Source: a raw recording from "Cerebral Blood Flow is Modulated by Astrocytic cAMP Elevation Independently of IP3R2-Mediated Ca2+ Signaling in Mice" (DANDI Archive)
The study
The authors express bPAC, a bacterial adenylyl cyclase that makes cAMP under blue light, in mouse cortical astrocytes by AAV. They ask whether raised astrocyte cAMP changes vessel diameter, and whether this needs calcium release through IP3R2. Other recordings image astrocyte cAMP or calcium; control mice, IP3R2 knockouts, startle and whisker stimulation serve as comparisons.

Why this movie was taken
It is one of many vessel recordings with light pulses of different lengths, not chosen for what it shows. A male bPAC mouse, 11 weeks, under ketamine-xylazine; the file lists the Itpr2(tm1Kmik) strain, but the caption does not say whether this animal is a knockout. Somatosensory cortex is seen from above by one-photon macroscope. Albumin-mScarlet labels plasma, so surface vessels are bright. Left: fluorescence. Right: smoothed change from the first 18 s, -5% black to +5% white; bright lines along both walls mean widening, dark lines narrowing, one of each movement. Blue light: 18.9-21.9 s; its leak may dim all vessels. The clip runs 0-119.2 s, 150 frames about 0.8 s apart, each averaging 4 raw frames. Small sideways shifts were corrected and broad brightness changes divided out. Scale not recorded.

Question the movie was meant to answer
Does the width of surface vessels change after the blue-light pulse, and if so, in which vessels, in which direction and when?

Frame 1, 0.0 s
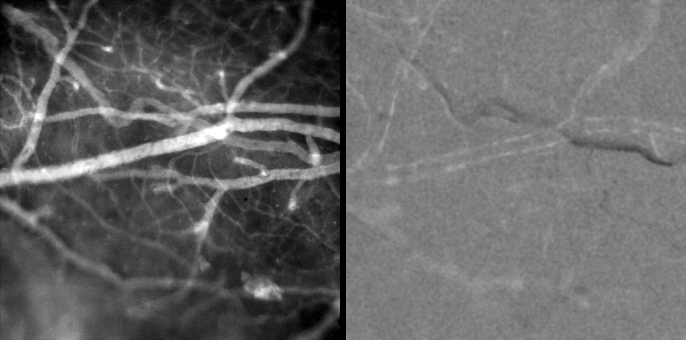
This is the pial circulation of anaesthetised mouse somatosensory cortex, with labelled plasma filling the vessel lumens. Pial arteries deliver blood and set its flow through rings of smooth muscle. Veins collect it, with little contractile wall. The thick, straight trunk fed by converging branches is probably a draining vein. The dimmer, winding vessel that comes from the upper left, passes the venous junction and continues beyond it is probably an artery, though flow direction is not visible.

Astrocytes, unlabelled here, wrap vessels below the surface with endfeet. Blue light will make bPAC raise their cAMP, testing whether this changes smooth-muscle tone, by whatever relay. IP3R2 status is unknown, so this recording alone cannot settle whether calcium release is required.

No light has been given yet, but the vessels are not static. The presumed artery's lumen is about a tenth dimmer than its own 18 s average beyond the junction, yet its walls have not moved inward, so less labelled plasma in the lumen, perhaps because more red cells fill it, fits better than constriction. The trunk and several branches carry faint bright lines along both walls: these veins are about 1-2% wider than average. Any later response must exceed such baseline swings.

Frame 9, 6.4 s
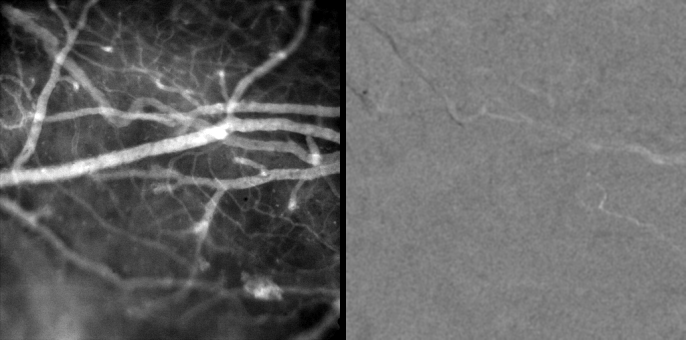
Before any light, the presumed pial artery already flickers in brightness, while the veins drift slowly. Its segment beyond the venous junction starts dark, turns bright at 1.6 s, dark again at 2.4 s, brighter by 4.0 s, slightly dark at 4.8 s and bright at 5.6-6.4 s. The stretch before the junction darkens most at 3.2 s and is still slightly dark when the far segment is bright, so the vessel does not change in unison. A thin branch leaving it stays dark from 0.8 to 3.2 s, through the artery's bright moment, and brightens faintly at 6.4 s; the branch follows its own course.

Through these reversals the artery's width stays within about 1-2%, although its lumen changes by up to a tenth. Varying red-cell content displacing labelled plasma, or uneven flow, is therefore likelier than smooth muscle opening and closing the vessel, though very small diameter changes cannot be excluded.

The veins behave differently: the trunk and its tributaries narrow smoothly by about 1.5-2% as their bright paired wall lines fade, a slow passive change.

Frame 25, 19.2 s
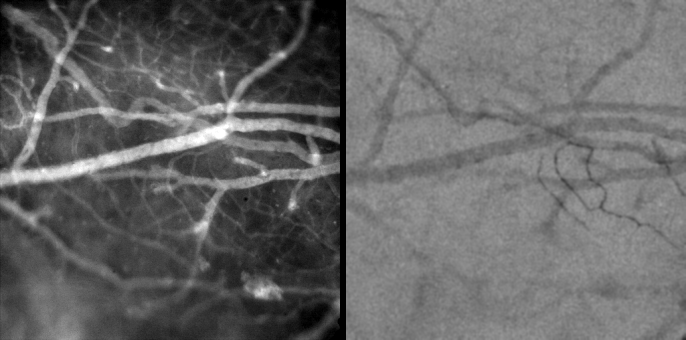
The presumed artery keeps flickering before the light, without a regular cycle and without a matching change in width. Its stretch before the venous junction brightens by about 12% at 9.6-10.4 s, returns to average within a second, brightens again at 12.8 s, dims at 15.2-16.8 s and is bright at 17.6-18.4 s. Even at 10.4 s its walls stay in place, so a plasma-richer lumen fits better than dilation. The thin branches turn over at other times: bright at 8.8 s, dark at 10.4 s, bright at 16.8 s and dark at 18.4 s. Uneven sharing of red cells between branches could produce such independent timing; local smooth-muscle tone is a less certain alternative.

The veins narrow slowly. The trunk and the large branch beyond the junction carry dark lines along both walls from about 14.4 s to light onset and are about 1% below average, passively emptier than at the start.

At 19.2 s, just after light onset, veins and arteries darken across their whole lumens, fitting the blue leak rather than constriction. The thin branches darken more, but they had already turned dark before the light. No cAMP-driven response can be claimed yet.

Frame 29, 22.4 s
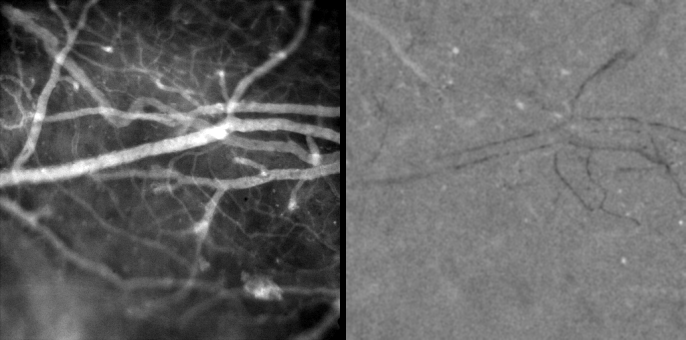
The presumed artery goes on flickering through the pulse, with no sustained widening or narrowing in any segment. Its lumen dims beyond the roughly 4% leak seen in the veins, by 13-14% beyond the junction at 20.0 s and upstream at 20.8 s, while its width is unchanged, so this resembles the earlier loss of plasma signal rather than constriction. Beyond the junction it is bright again at 21.6 s and slightly dark at 22.4 s, when the upstream stretch brightens. The thin branches fade toward average, then darken again. Segments still change at different moments, as red-cell content or flow would if it varied along the tree.

With the light off, the veins' whole-lumen dimming disappears, confirming the leak. The trunk and several branches show thin dark lines along both walls and are about 1-2% narrower than average. Reduced inflow or pressure could let these compliant vessels shrink passively, but this narrowing was already present several seconds before the light. Astrocyte cAMP should be rising, although it is not measured here; no vascular response stands clear of baseline yet.

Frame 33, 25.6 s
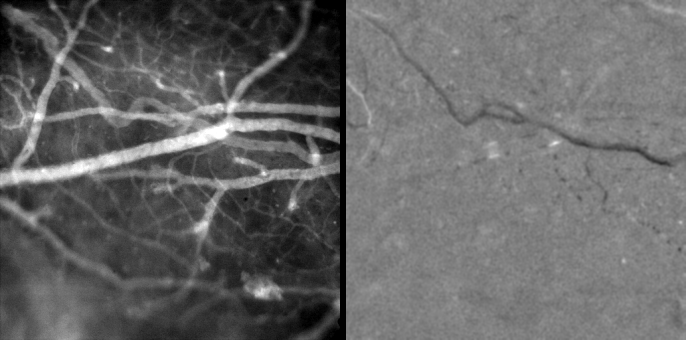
The presumed pial artery's lumen now dims along almost its whole visible course, the most coherent arterial change so far outside the pulse. Beyond the venous junction it is bright at 24.0 s and dims by 24.8 s while its upstream stretch is still faintly bright. By 25.6 s one dark path joins both stretches, including the small loop between them, about 14% down beyond the junction and 8% upstream. The light is off and the veins hardly dim, so leak is excluded.

This does not look like constriction: a vessel losing that much signal by contracting should narrow by several percent, yet its walls stay in place. More probably the lumen holds less labelled plasma, because red cells or flow are redistributed within the arterial tree. An astrocyte cAMP signal acting elsewhere could cause this, 6-7 s after light onset, but earlier dimmings needed no light. Nor do all vessels follow: a thin vessel at the left edge brightens from 24.0 s, so it holds more plasma or is wider.

The trunk's dark wall lines mostly fade, so the slight venous narrowing that began before the pulse is ending. Whether the arterial dimming persists is the next test.

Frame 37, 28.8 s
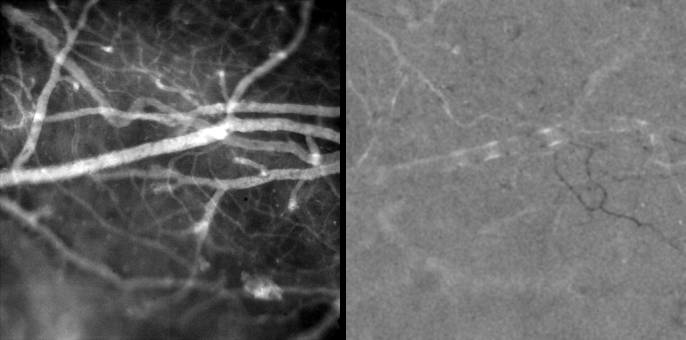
The presumed artery's lumen stays dim from 25.6 to 27.2 s, its deepest and longest coherent dimming so far, then refills. Beyond the venous junction the dark path weakens sharply by 28.0 s, while the upstream stretch is still 9% down; by 28.8 s both are back to average or slightly bright. Width does not fall with the signal, so fewer labelled-plasma-rich moments in the lumen, not a brief constriction, remain the better reading. Heartbeat undersampling explains it poorly: under this anaesthesia mouse hearts beat about 200-300 times a minute (PMC8222234), so each frame averages about three or four beats.

The thin branches do not follow. They nearly vanish from the change map at 28.0 s, then the whole looped network darkens by 28.8 s.

Veins now begin to change. The trunk gains bright lines on both walls, strongest in short patches near the junction, and is almost 1% wider, with the left vein slightly more. The tributary above the trunk brightens broadly. Passive distension by greater inflow or venous pressure is possible, but lines of this strength existed before the light.

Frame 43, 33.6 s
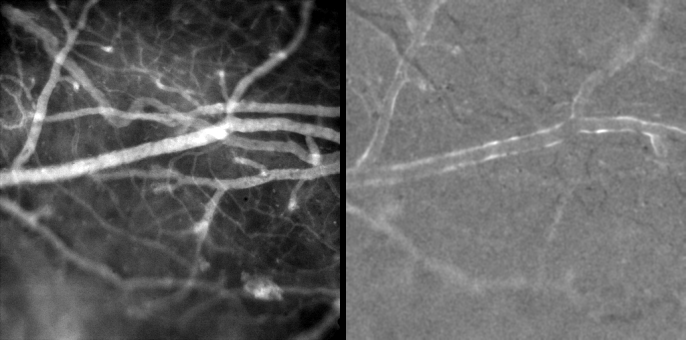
The draining veins now widen together, in the first change here that builds steadily instead of flickering. The trunk's bright patches join into nearly continuous lines along both walls, and the large branch beyond the junction gains a strong pair. From 29.6 s their widths exceed the pre-light range, and by 33.6 s trunk, large branch and left vein are about 3-4% wider, the upper tributary about 2%. The lower-left vessel mainly brightens. Paired lines and stationary centres rule out sideways movement.

Veins have little muscle, so this is probably passive distension by greater inflow or downstream pressure. Arterioles dilating below the surface could supply that inflow, unseen here, since the surface artery does not widen: beyond the junction its lumen dims at 30.4 s, and the upstream stretch dims from 31.2 s, both without a change in width. The thin branches stay dark to about 32.8 s and fade by 33.6 s.

Timing, 10-15 s after light onset, allows a cAMP-linked response but does not prove one. Strong light alone can relax arteriolar smooth muscle in mice without any light-driven enzyme (PMC5290324), so photodilation is a second candidate beside spontaneous filling.

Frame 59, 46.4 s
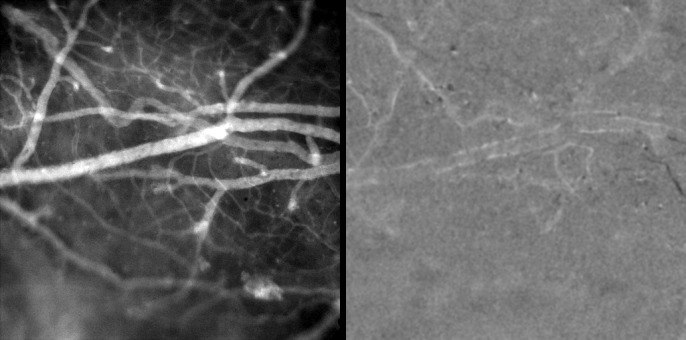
The draining veins reach their greatest width and then lose it slowly. Trunk, large branch and left vein peak about 3.5% above baseline at 33.6-35.2 s, still carry bright lines along both walls at 44.0 s (about 2% wider), and are near 1% by 46.4 s. The upper tributary follows, and the lower-left vessel's diffuse brightening is much reduced by about 44 s. This smooth, multi-vessel course fits compliant veins passively emptying as inflow or pressure falls.

The presumed artery flickers on without a matching change in width. It is slightly bright on both sides of the junction at 36.8 s, dim along nearly its whole course at 40.8-41.6 s, and recovered beyond the junction at 42.4 s while the upstream stretch is still about 11% down. At 46.4 s the upstream stretch is bright and thin branches below the junction brighten, while a thin vessel near the artery's far end darkens. Such brief, local changes suggest shifting red-cell content or flow more than smooth-muscle tone. No surface arterial dilation accounts for the venous swelling, so its source, and any link to astrocyte cAMP, remains unproven.

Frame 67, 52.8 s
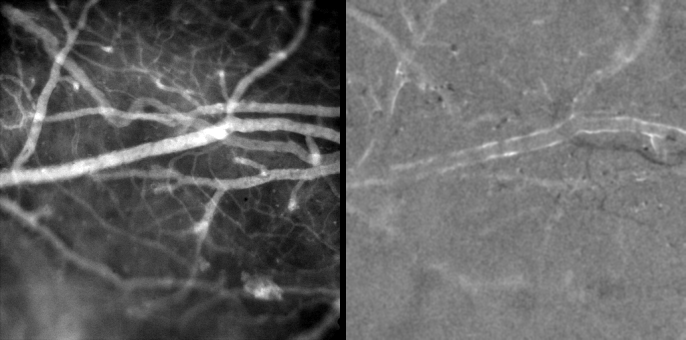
The draining veins widen a second time with no new light pulse. The trunk's paired wall lines are weakest around 48-49 s, when trunk and large branch are within about 0.5% of baseline, then return along both; by 52.8 s they are about 3% wider. The upper tributary brightens and a short side branch gains wall lines, so this again spans several vessels. The rise takes about 3 s, faster than the first. Passive filling from fluctuating inflow or venous pressure is likely. Because the veins did not fall clearly below their pre-light width in between, this may be a fresh spontaneous swing or the second peak of one prolonged response; the recording cannot tell these apart, and a cAMP link is neither shown nor excluded.

The presumed artery dims piecemeal, with its width unchanged: the dark path lies near the junction at 47.2 s, extends beyond it by 48.8 s and fills the upstream stretch by 49.6 s. Upstream it is bright at 52.0-52.8 s, while the segment beyond dims again. This local, out-of-phase flicker suggests varying red-cell content or flow, and offers no arterial dilation to explain the venous filling.

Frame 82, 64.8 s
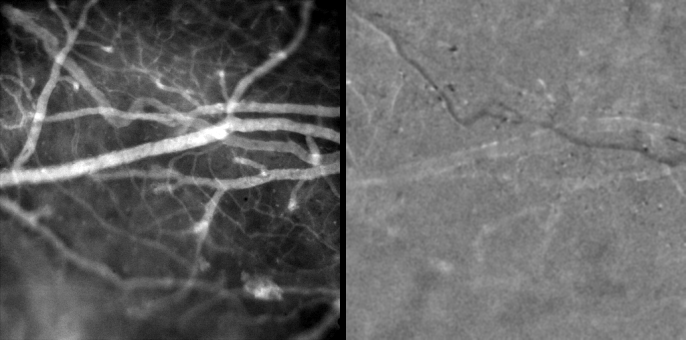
The draining veins complete their second distension and then relax. Trunk, large branch and left vein peak about 3% above baseline at 55.2 s, nearly as wide as the first time, are still clearly wide at 56.0 s, and are about 1% above baseline by 64.8 s as their paired wall lines weaken. Falling inflow or pressure could let them empty passively, but flow is not measured.

The presumed artery spends most of the interval dim. Its lumen is down by about 10% on both sides of the junction at 55.2 s, dim along nearly its whole course at 59.2 s, slightly bright at 62.4 s and dim throughout again at 64.8 s. Its width does not fall with this loss of signal, so lasting constriction is not shown; more red cells in the lumen or altered flow fit better. The most upstream stretch carries a bright line beside the dark one, a small sideways shift that adds to the pattern there. Thin branches below the junction instead brighten at times, so the dimming is not tree-wide. Some 35-45 s after the light, a delayed cAMP effect on arterial flow is possible, but earlier dimmings looked alike.

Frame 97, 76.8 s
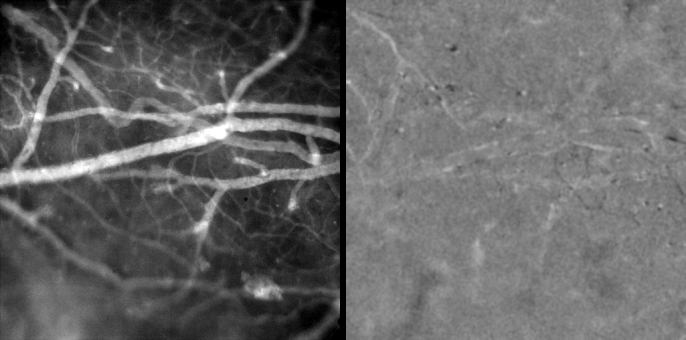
The presumed artery's lumen swings on both sides of its baseline brightness. It is near average by 67.2 s, and its stretch before the venous junction is about 11% brighter at 68.8 s. The segment beyond the junction dims by 70.4 s, almost the whole course is dark at 71.2-75.2 s, and by 76.8 s this has gone, with a bright line beyond the junction. The width of these stretches does not rise and fall with the signal, so the swings report plasma content or flow better than smooth-muscle tone. A bright line along one wall of the most upstream stretch outlasts them, a small lasting displacement.

Thin branches below the junction brighten while the artery is dim, most at 73.6-75.2 s, then turn dark by 76.8 s. Red cells shared unevenly at branch points could enrich one vessel in plasma while depleting another; whether the branches also change width cannot be resolved.

The trunk keeps only faint paired lines, falling to baseline width at 72.0 s and slightly clearer at 75-76 s. Nothing here is tied to the light.

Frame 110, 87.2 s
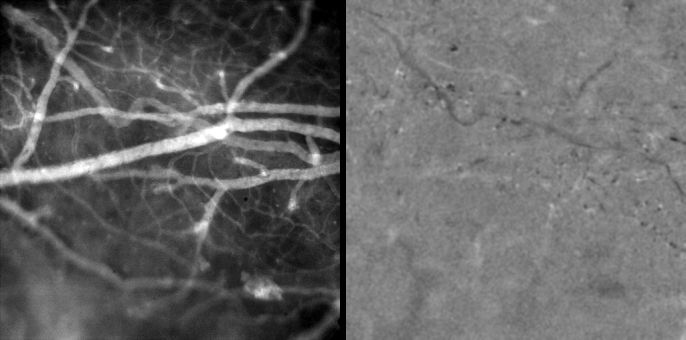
The presumed artery dims along its whole course once in this interval and otherwise changes piecemeal. Upstream, the bright line along one wall persists to about 82 s, with a dark partner at 80.0 s that marks a sideways shift. A broader dark band replaces it by 84.8 s, when both sides of the junction are 6-7% down, and deepens upstream at 85.6 s. Beyond the junction, the artery is bright at 80.0 s, near average at 81.6 s, dark at 84.0-84.8 s, bright at 85.6 s and mildly dark at 87.2 s. Its width stays steady through these reversals, so changing red-cell content or flow is likelier than smooth muscle contracting and relaxing within a second or two.

The veins fall to or slightly below their pre-light width: the trunk is within about 0.5% of it and the large branch beyond the junction up to about 1.4% below, as its faint lines turn dark. They are passively a little emptier. More than a minute after the light, nothing distinguishes this arterial dimming from earlier ones.

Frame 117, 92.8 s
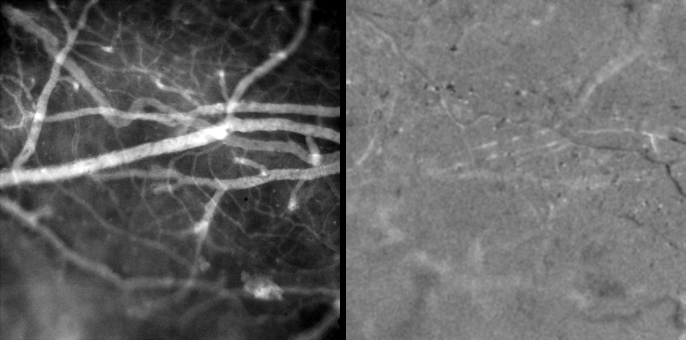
The draining veins begin to widen again at the end of this interval, about 70 s after the light. A short side branch beyond the junction brightens from 89.6 s and stays bright. The upper tributary brightens by 92.0 s, and at 92.8 s the trunk regains paired wall lines near the junction; trunk and large branch are then about 1.3% wider and the tributary about 2%. The many vessels involved favour passive filling over movement. If it persists, this smaller third rise supports a slow fluctuation in inflow or venous pressure that needs no light.

The presumed artery's flicker continues without a change in width. Beyond the junction it brightens at 88.8 s, upstream at 89.6 s as a thin vessel at its far end darkens, and nearly the whole course is mildly dark by 91.2 s. A winding branch goes from dark at 89.6 s to bright at 92.0 s, then fades. Reversals this quick and local suggest changing red-cell content or flow, rather than vessels opening and closing.

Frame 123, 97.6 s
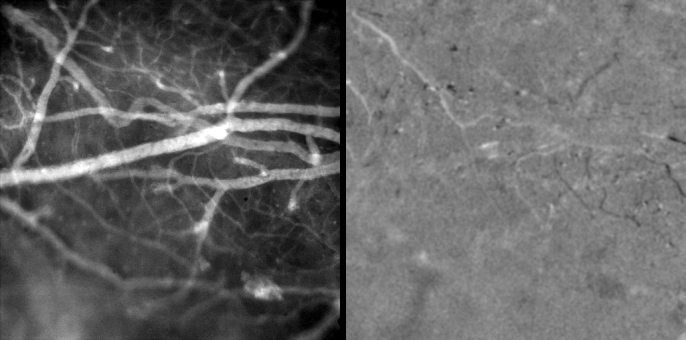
The draining veins complete a third distension, but it is smaller and briefer. The trunk peaks just under 2% above baseline at 93.6 s, its paired wall lines strongest in one short stretch, and is within 0.5% by 97.6 s. The side branch fades over the same few seconds and the lower-left vein dips, so inflow or downstream pressure has probably fallen back and let these compliant walls recoil. The upper tributary goes further, from broadly bright to a single dark line at 96.8-97.6 s; with only one line, a sideways shift explains this as well as narrowing. A swing so long after the light supports a spontaneous origin for changes of this size.

The presumed artery beyond the junction is dark at 93.6 s, bright at 94.4-95.2 s, dark at 96.0 s and bright again at 97.6 s, and upstream it brightens through the loop by 97.6 s. Its width does not follow, so these are changes in plasma content or flow rather than in tone. Below the junction, one thin branch brightens as its neighbours darken, so red cells are probably still shared unevenly between branches.

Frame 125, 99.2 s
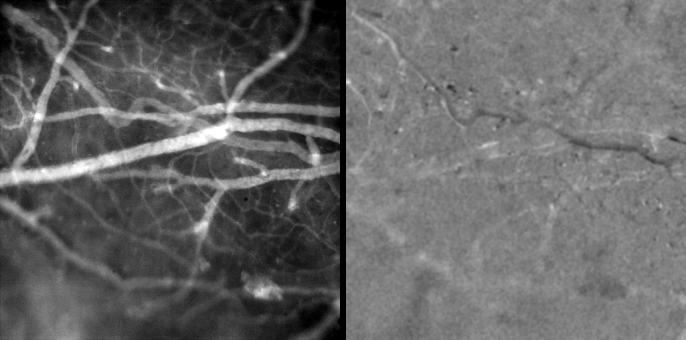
The presumed artery's lumen turns from average or bright to dim along most of its course, and the change starts beyond the venous junction. That segment dims by 98.4 s, while the upstream stretch is still bright. By 99.2 s it is about 10% down and the dark path reaches back through the loop. Only the most upstream stretch keeps its bright line, which follows one wall and marks a small displacement. The vessel's width hardly changes, so a front of blood with less labelled plasma, or altered flow, is likelier than a contraction spreading along the smooth muscle. A similar order appeared at 24-26 s, but two cases do not establish a direction of travel.

The thin branches below the junction do not join in: dark ones fade toward average. The trunk widens slightly to about 1% above baseline and the vessel below it brightens faintly, perhaps slight venous refilling. Nearly 80 s after the light, spontaneous fluctuation remains the likelier origin.

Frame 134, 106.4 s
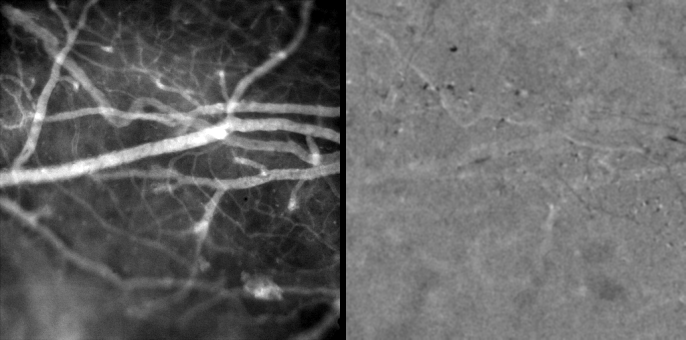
The presumed artery refills after two dim frames, then flickers in separate segments. The dark path is still present at 100.0 s and gone by 100.8 s, and the upstream stretch carries its strongest bright line at 100.8-101.6 s. That line lies along one wall and coincides with the stretch's largest sideways displacement so far, so movement explains much of it. The segment beyond the venous junction darkens again at 104.0-104.8 s and turns bright by 106.4 s. Width changes little throughout, so neither the dimming nor the brightening shows that smooth muscle changed the vessel's calibre. Thin branches below the junction brighten at 104.0-104.8 s, while the adjoining artery is dim, and are dark by 106.4 s, when it is bright; red cells shared unevenly between them could do this.

The draining veins refill slightly: trunk and large branch are about 1% wider at 100-102.4 s, then fall back to baseline or slightly below by 106.4 s as passive filling subsides. This weaker swing, over 80 s after the light, again looks spontaneous.

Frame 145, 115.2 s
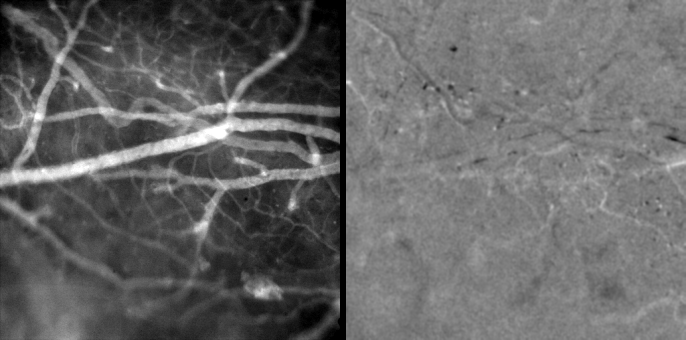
The presumed artery and its fine branches reverse several times in 9 s while the artery's width stays nearly constant. A broad dark path runs along nearly its whole course at 108.0 s, yet by 109.6-110.4 s the upstream stretch is average or bright and the segment beyond the venous junction near average. That segment dims again at 112.0 s, gains adjacent bright and dark lines at 113.6 s, suggesting sideways movement, and at 115.2 s is near average while its far end brightens.

The looped branches below the junction brighten at 109.6 s, are dark by 111.2-112.0 s and brighten again at 115.2 s. Only part of this matches the artery, so the branches probably receive their own mix of plasma and red cells. Flow or red-cell content is a simpler cause of such quick, stationary-walled changes than smooth-muscle tone.

The draining veins are narrower than before the light: trunk, large branch, left vein and upper tributary carry dark wall lines and settle about 1% below baseline, as after a fall in inflow or pressure. More than 85 s after the light, no sustained cAMP-linked diameter change is evident.

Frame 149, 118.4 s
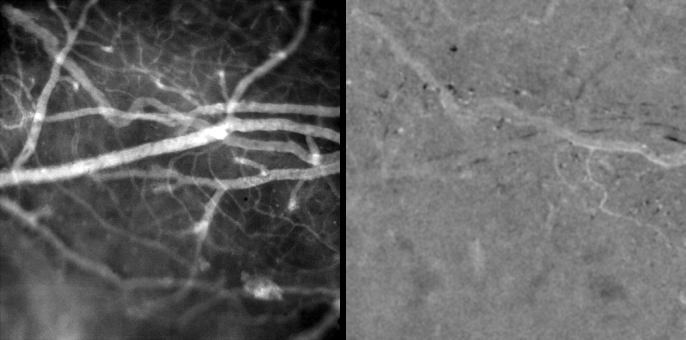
The presumed artery ends the interval fuller of labelled plasma along its whole visible course, its most coherent brightening since the light. Upstream, paired bright and dark lines, suggesting sideways shift, give way by 116.0-116.8 s to broad, patchy brightening. This weakens at 117.6 s, then one continuous bright band runs through the loop and beyond the venous junction at 118.4 s, 10-13% above average. The band spans the lumen without a dark partner, so displacement does not explain it, but the walls have not moved outward to match, so dilation does not either. Fewer red cells or altered flow is the likelier cause. Looped branches below the junction stay bright from 116.0 s, so here artery and branches change together.

The trunk, large branch and upper tributary keep dark wall lines, clearest around 116-117 s, when they are 1.5-2.4% below baseline, and slightly fainter by 118.4 s: a small passive narrowing. Almost 100 s after the light, the arterial change has no evident link to it.

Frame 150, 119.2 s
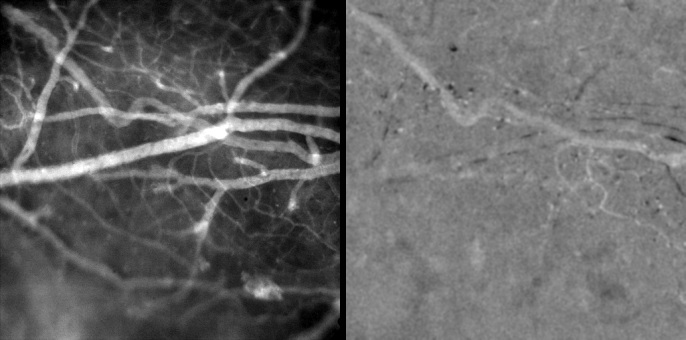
The presumed artery's brightening outlasts a single frame: its bright band still runs along the whole visible course and is stronger upstream and through the loop. Beyond the venous junction, the brighter line along one wall evens out into a band across the lumen, which favours a lumen richer in labelled plasma over sideways shift. The vessel's width still has not grown with its signal, so relaxing smooth muscle is not shown. Looped branches below the junction stay bright, but a thin vessel near the artery's far end turns dark, so not every small vessel follows.

The veins remain about 1-1.5% narrower than before the light; the dark wall lines sharpen in the left vein and hold in the trunk and the branches beyond the junction.

Overall, the veins widened by about 3.5%, beginning roughly 10 s after light onset, but a nearly equal second swing at 52-56 s and smaller later ones came without new light. The artery flickered in brightness before and after the pulse, with no demonstrable change in diameter. The venous rise is a candidate response, but this single recording cannot attribute it to astrocyte cAMP, and cannot test IP3R2 dependence.

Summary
Pial arteries set cortical inflow through smooth-muscle tone, while thin-walled veins mostly follow inflow and pressure. Artery and vein identities are inferred here, because flow direction is not visible. The two behave very differently. The presumed artery's lumen flickers by about 5-14% in brightness within a second or two, before and after the light, but its width does not follow, so changing red-cell content or flow is likelier than constriction and dilation. The blue pulse (18.9-21.9 s) dimmed all vessels by leak. The artery's deepest coherent dimming came at 25.6-27.2 s, and it ended bright at 118.4-119.2 s. The veins change width slowly and together. They narrowed from about 1.5% above to 1% below average before the light, exceeded their pre-light range from 29.6 s, peaked about 3.5% wide at 33.6-35.2 s and nearly returned by 48 s. They peaked again near 3% at 55.2 s, then briefly near 2% at 93 s and 1% at 100-102 s, and ended 1-1.5% narrow. Passive filling probably explains these swings; what drives it is not seen.

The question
The movie answers this partly. Surface veins do change width after the pulse: trunk, large branch, left vein and upper tributary widen by 2-4% from about 29 s, shown by paired bright wall lines. The presumed artery shows no resolved diameter change; its dimming at 25.6-27.2 s leaves its walls in place. Whether the light caused either change is not settled. Veins also widened after a 3 s pulse in another recording of this mouse and in one of another bPAC mouse, but not after a 200 ms pulse in this mouse or a 1 s pulse in one control mouse. That makes the venous rise a real candidate response. Against it, veins in the other recording of this mouse drifted by a similar amount before its pulse, and here a second swing nearly as large came without light. Light alone can relax arterioles in mice without light-sensitive proteins (PMC5290324), so a control with the same 3 s pulse is needed. Unknown genotype prevents any IP3R2 conclusion.

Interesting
1. The artery's signal changes by a tenth while its width stays steady, whereas vein width changes of 1-3% are easily seen. I am fairly sure this is not simple vasomotion, less sure that red-cell content or flow explains it. Pulsation is a weak explanation, since each frame averages several heartbeats. Fast imaging with labelled red cells and ECG would test it.

2. Veins distend repeatedly without surface arterial dilation. Deeper arterioles or systemic pressure may drive this. I am sure of the recurrence, unsure of the cause, and unsure whether the peaks at 35 and 55 s are two swings or one prolonged response. Deep two-photon diameter imaging with blood pressure and breathing records would separate these.

3. The looped thin branches barely follow the artery they join: they are sometimes opposite (75.2 s, 104.8 s), sometimes alike (118.4-119.2 s). Uneven sharing of red cells at branch points could explain this. Confidence is moderate in the pattern, low in the mechanism. Simultaneous red-cell flux in artery and branches would test it.

